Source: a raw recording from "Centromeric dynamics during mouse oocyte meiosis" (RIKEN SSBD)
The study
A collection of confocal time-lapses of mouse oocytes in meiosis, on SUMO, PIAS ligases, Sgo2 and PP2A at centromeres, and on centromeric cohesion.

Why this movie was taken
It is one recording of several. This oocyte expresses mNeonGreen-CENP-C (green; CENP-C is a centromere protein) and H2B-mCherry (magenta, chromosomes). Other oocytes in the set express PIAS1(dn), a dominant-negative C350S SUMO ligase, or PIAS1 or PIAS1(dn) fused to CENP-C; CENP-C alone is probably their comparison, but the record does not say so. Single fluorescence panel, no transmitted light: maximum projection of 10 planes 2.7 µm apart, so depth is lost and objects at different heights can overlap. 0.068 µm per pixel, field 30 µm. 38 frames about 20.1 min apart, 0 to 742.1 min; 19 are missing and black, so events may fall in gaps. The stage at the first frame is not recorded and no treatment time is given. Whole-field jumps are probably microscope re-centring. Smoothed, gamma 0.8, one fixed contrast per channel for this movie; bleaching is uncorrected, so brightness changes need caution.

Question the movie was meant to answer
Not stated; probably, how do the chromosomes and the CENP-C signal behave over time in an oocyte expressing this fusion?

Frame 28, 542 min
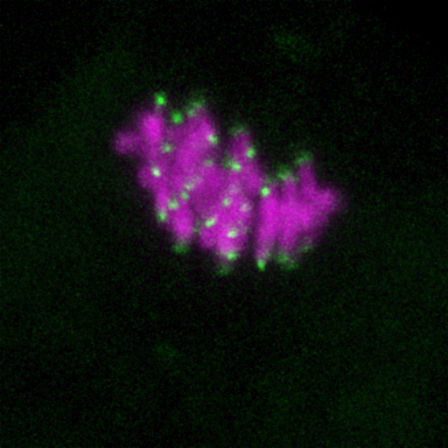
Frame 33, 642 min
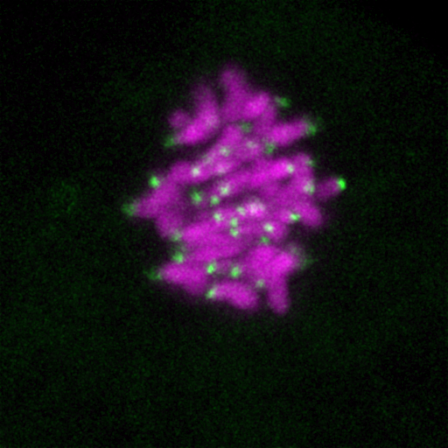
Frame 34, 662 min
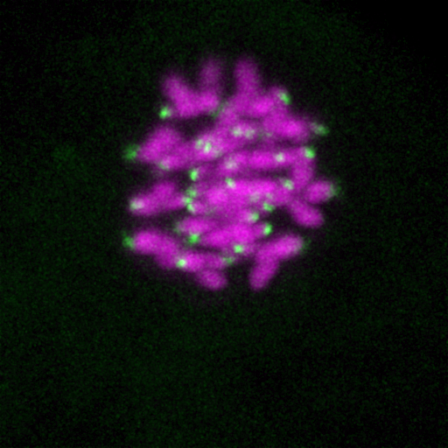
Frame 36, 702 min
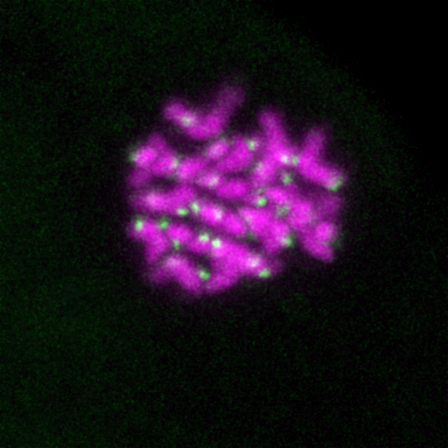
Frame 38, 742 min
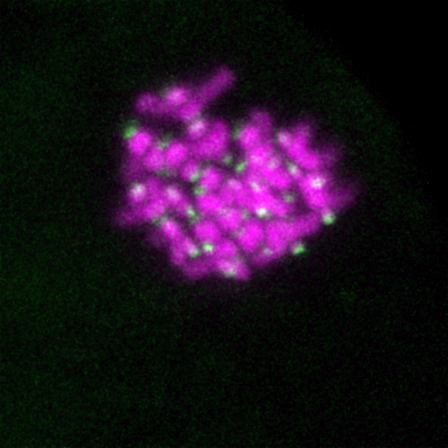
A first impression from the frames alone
Two classes of chromosome seem to share one spindle: short, bipolar-looking rods in the core and outward-facing bodies on both sides. Frames: at 562 min the rods cross most of a compact plate, with CENP-C foci at both edges. At 662 min several core rods are short, with foci roughly 5 µm apart, while other foci on the same axis spread over about 14 µm on bodies whose CENP-C faces outward and arms trail inward. So the array widened while some core rods look shorter, which uniform stretching of all bivalents would not give. Established: bivalents overstretched during a long meiosis I can come apart into univalents, while others stay joined. Inference: some bivalents may have lost their links while the rest held, giving a mixed population without anaphase. Stagger of intact bivalents and overlap in depth could mimic this.

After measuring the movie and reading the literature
Tilting chromosome plate may mimic two chromosome classes
In one mouse egg cell the aligned chromosomes late in the film look like short central rods flanked by outward-facing pieces; this is most simply explained by intact pairs on a plate turning towards the viewer, but a flattened image cannot rule out that some pairs came apart.

The deciding test, linking each centromere to its chromatin in three dimensions, cannot be run on a maximum projection. What follows concerns one oocyte.

What is seen: after a compact plate at about 461 min, the array widens along the rod axis. CENP-C foci span 9.5 µm at 461 min and about 14 µm at 642-662 min. Projected rods shorten, most clearly after 662 min. No anaphase is seen by 742 min. So the first reader described a real change in the image.

What is not shown is a second class of chromosome. At 662 min 11 of 12 outermost foci have a partner further in on the same axis, more than random points give (7.3±2.0); at 642 min the same count is no better than chance. Eighteen pairs are found at 662 min against 12.3±1.6 by chance, but their spacing is close to random, so single pairings are not proven.

The simplest account is a plate of intact pairs turning towards the line of sight, which shortens every pair and spreads the disc. A simulated plate tilted by 45° reproduces the measured spacing, extent and scatter at 662 min, and by 702-742 min the outline is roundish with arms at the rim. Near end-on arrays do occur in this dataset: in L6 about 20 discrete bodies form a round field before segregation.

Several results weaken this. A simulation of stagger with shorter bivalents and no tilt fits equally well; rod length failed as a tilt gauge across movies. The array was equally wide at 241 min while rods were not short. Brightness gives no depth gradient. Fine-scale body counts here are 26-33, against 18-22 in end-on L6 and 30 in L6 just before segregation, though coarse counts are 14-20. This leaves room for separated chromosomes.

None of 5 other movies shows a lasting array like this. L6 frame 18 looks similar but is separated 20 min later; L14, the other CENP-C oocyte without anaphase, keeps a compact plate.

Bivalents separating into univalents is known from 3D tracking in aged mouse oocytes (PMC4507009); only a collective, lasting version would be new, and that is not demonstrated. The source paper was not found. Verdict: a real change in projection, most likely viewing angle (65%), with intact stagger (18%) and partial separation (12%) as live rivals; the cause is untested.

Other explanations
1. Real axial stagger or loosening of intact, shortened bivalents without tilt, about 18%. FOR: simulation fits equally; wide stagger existed at 241 min. AGAINST: does not by itself give the round outline with rim arms.

2. Some bivalents separated into univalents while others held (the reader's reading), about 12%. FOR: 26-33 fine-scale H2B bodies v 18-22 in the end-on control; gaps and a lower-right V-shaped body with one clear CENP-C end. AGAINST: 11 of 12 outer foci have an inner partner at 662 min, above chance; body count is 14-20 at coarse smoothing, and arms and overlaps inflate it. Univalents could still pair by chance in this test.

3. Anaphase onset, stalled or slow, about 4%. FOR: L6 frame 18 looks alike. AGAINST: no separation over 100 min here; L6 is separated at the next frame, 20 min later.

4. Noise or display scaling, under 1%. Fixed-threshold area rises as H2B brightens, but focus extents change too.

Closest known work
Nearest: PMC4507009 (opened, passages), Sakakibara et al. 2015. Same: mouse oocytes, CENP-C and H2B-mCherry, bivalents separating into univalents in MI. Different: 3D tracking; single bivalents exceed 12 µm, then oscillate independently, in aged oocytes; 0 of 167 young oocytes had MI segregation errors. What would be left as new is many bivalents separating together on one plate, which is not demonstrated here.

PMC8448345 (opened, passages): spindle rotation in mouse oocytes, but in anaphase II and driven by furrow and cortex; shares only the idea of reorientation.

PMC4755749 (not opened, abstract): bivalent disintegration in human oocytes.

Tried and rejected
- milp matching failed, library lacks it; replaced by graph matching.
- Focus count: cannot separate bivalents from univalents.
- Left/right brightness as depth cue: inconsistent.
- Pair separation alone: near random from 662 min.
- Outer-focus pairing: above chance at 662 and 742, not at 642 or 702.
- Autocorrelation as absolute tilt gauge: failed its control.
- H2B body count: about right in L6 (18-22 for 20 bivalents), scale-dependent in L4.
- My earlier claim that 241 min shows the same geometry was withdrawn: equally wide, but rods not short.

